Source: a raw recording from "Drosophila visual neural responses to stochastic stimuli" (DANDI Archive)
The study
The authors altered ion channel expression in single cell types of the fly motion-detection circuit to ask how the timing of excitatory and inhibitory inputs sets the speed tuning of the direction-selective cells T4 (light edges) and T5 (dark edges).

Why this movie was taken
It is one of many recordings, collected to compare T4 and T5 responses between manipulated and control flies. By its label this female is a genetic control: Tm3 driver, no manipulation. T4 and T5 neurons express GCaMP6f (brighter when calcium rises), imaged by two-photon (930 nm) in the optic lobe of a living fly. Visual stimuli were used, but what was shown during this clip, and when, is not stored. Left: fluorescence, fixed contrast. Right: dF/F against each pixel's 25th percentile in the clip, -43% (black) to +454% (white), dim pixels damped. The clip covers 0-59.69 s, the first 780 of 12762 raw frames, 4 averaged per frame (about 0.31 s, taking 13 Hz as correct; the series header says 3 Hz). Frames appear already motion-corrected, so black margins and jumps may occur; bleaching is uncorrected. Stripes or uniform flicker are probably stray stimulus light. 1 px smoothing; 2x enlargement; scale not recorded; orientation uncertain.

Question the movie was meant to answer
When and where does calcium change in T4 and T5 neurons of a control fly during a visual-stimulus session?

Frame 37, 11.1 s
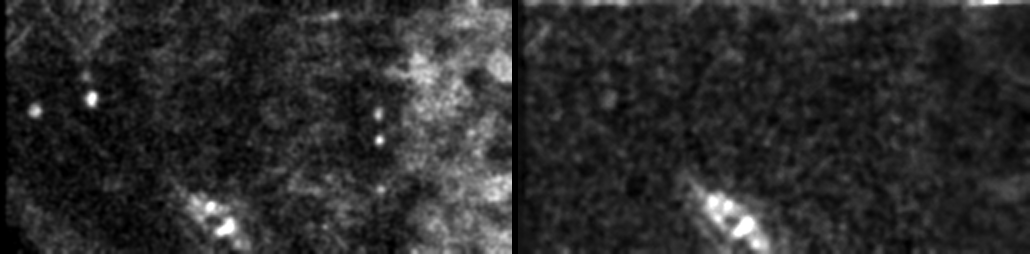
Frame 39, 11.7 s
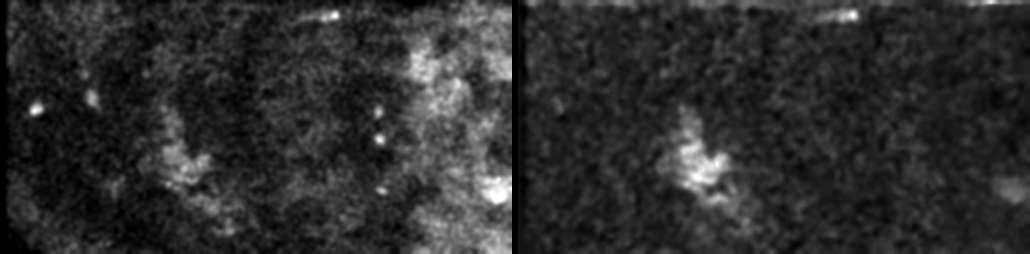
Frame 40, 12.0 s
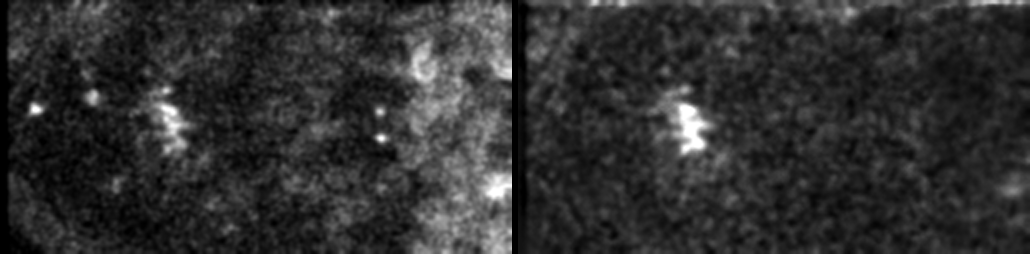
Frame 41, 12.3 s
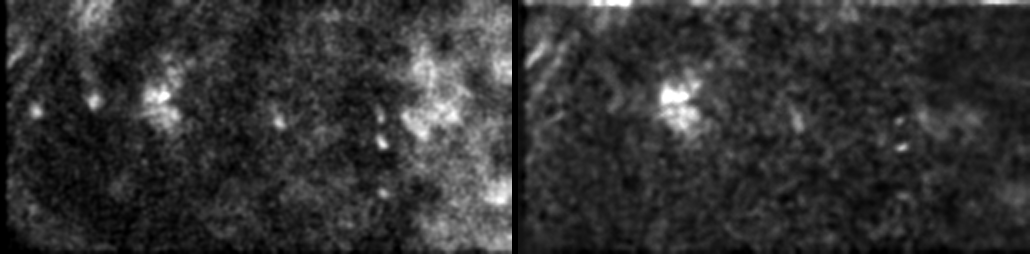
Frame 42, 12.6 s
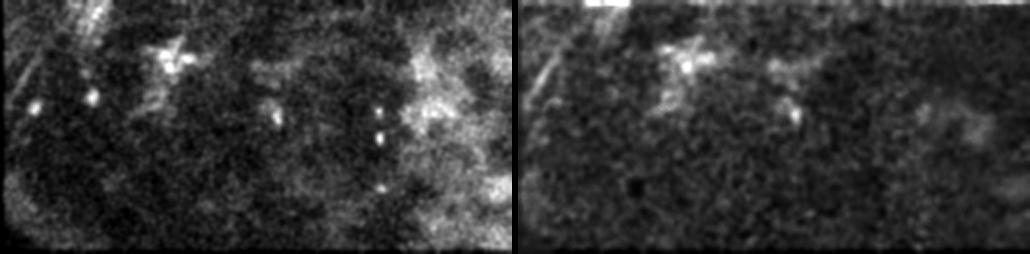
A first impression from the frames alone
The rim brightens early in light-edge sweeps of both inferred directions, so its timing does not mirror as a retinotopic site should. Seen: the rim brightens about 9-10 s, 33.5-34.2 s and 57.2 s. By the notes the glow starts to rise near 8, 32-33 and 56 s, so the rim lags it by only about 1-1.5 s each time. Established: a site looking at one side of the display should respond early for one direction and late for the other. The lobula plate columns do this; the rim does not. Inference: the rim may hold cells responding to the onset of brightening, neurites serving both sides of the field, or T4 dendrites in the proximal medulla with broad input.

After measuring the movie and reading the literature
Edge of fly motion circuit answers light twice
In a fly watching a screen that seems to brighten from alternating sides, a curved band of tissue lights up early in every brightening, but one end of it also follows the moving edge, so the band is not one site and only part of it breaks the expected mirror timing.

What could not be tested comes first. The stimulus is not stored, no flash occurs in the clip, and each direction has one full sweep. The cause of the early rim response is therefore inferred.

T4 neurons detect moving light edges; their dendrites lie in the innermost medulla layer and their axons run to the lobula plate (PMC6797552). The first reader saw a curved rim brighten early in light sweeps of both directions and argued that a retinotopic site should be early in one and late in the other.

The brightening is real in 3 of 3 sweeps: lower rim 8.6, 33.2 and 57.2 s, z 7.0, 13.9 and 9.6, surviving four backgrounds. A fifth treatment lowers the first to z 3.6, still above quiet windows (2.2). In-plane jumps of 2.5-6 px do not brighten the rim (8 of 8 quiet frames).

The rim is not one site. The upper rim peaks late in sweep 1 (12.9 s), which the reader missed, and at 34.2 s in sweep 2. A mirrored site has a constant latency sum: non-rim tissue gives 7.4 s, and 4 of 5 qualifying rim blocks give 6.8-8.0 s. The lower rim gives about 2.5 s and lacks partner responses. So the reader's refutation test is met for the upper rim and not for the lower.

Other flies split. A rim was measurable in 4 of 5. In a second Tm3 control, all three rim thirds respond early in every sweep while the columns mirror, which supports the reader; but its lag is near zero, it rides on a light step, and some columns share it. A Tm3-Slo rim is early too, without a working mirror control. In the Mi4-TNT fly 44 of 44 rim blocks mirror, with an early bump in sweep 1 only. One control shows no reliable signal.

The best explanation is T4 dendrites giving an ordinary retinotopic edge response plus an early ON response to brightening. Against a direction-blind response, the lower rim's sweep-2 peak is twice sweep 1, and the lag varies between flies. A lower-rim peak at 47.7 s in a darkening phase does not fit a pure light-edge site. Display geometry and direction-selective patches remain open. The nearest paper opened, PMC13211874, images T4 terminals during full-field ON flashes; only the presumed dendritic site and sweep timing would be new. Frame averaging and smoothing cannot make seconds-long local responses, but the short excerpt limits repeats. The source paper could not be opened; its record does not mention this.

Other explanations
1. Direction-selective patches with different positions seen in each sweep, about 20%. For: sweep-2 amplitude twice sweep 1. Against: all four T4 subtypes cover each column (established), so missing partners near 13 and 37-38 s need uneven labelling.
2. Display geometry (several edges, several starting places, or the lit edge visible early from both sides), about 25%. For: stimulus unknown, glow has steps, columns in rec_15982526 also show some early signal. Against: columns give near-constant latency sums in the main movie and rec_15982526.
3. Stray light on the detector: under 5% in the main movie (local, transient, survives all backgrounds); about 15% for the early peaks in rec_15982526, which coincide with a light step.
4. Displacement or focus change: under 10%. In-plane jumps excluded; z-shift cannot be.
5. The whole rim fails to mirror: excluded for the upper rim here and for the rim of the Mi4-TNT fly; it does fit rec_15982526.

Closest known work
Nearest: PMC13211874 (opened): T4 and T5 axon terminals imaged during full-field ON and OFF flashes; C2/C3 suppress T4 responses to ON flashes. Same: T4 calcium response to light without motion. Differs: terminals, true flashes. Left as new: an early, non-mirroring response in the presumed dendritic layer during edge sweeps.
PMC6797552 (opened): T4 axons join medulla and lobula plate without crossing, conserving retinotopy. Anatomy only.
PMC13096777 (opened): T4 dendrites in M10, dendritic calcium imaging with gratings. No sweep-latency map.
PMC8371135 (opened): T4 ON, T5 OFF; T5 inputs. Differs: OFF pathway.
PMC5047565 (not opened; abstract only): lobula plate as a topographic map; axon terminals.

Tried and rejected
Whole rim as one site: hides two peaks. Stray light as sole cause in the main movie: rejected. In-plane displacement: rejected. Block mirror control in rec_15982526 (rho -0.01) and rec_15982352 (0.14) failed; column-by-column control then worked in rec_15982526 but not in rec_15982352. Claim that the onset response is rim-only: dropped, because columns in rec_15982526 also show it. Tissue-free corner as background: too small and clipped. Could not be run: averaging over further 48 s cycles, full-field flashes, z-motion. Processing: 4-frame averaging (0.31 s) and 1 px smoothing cannot create a seconds-long local response or move a peak from 9 to 13 s; the dF/F panel was not used; the excerpt (6% of the recording) does limit repeats, and rim ROIs were hand-drawn.

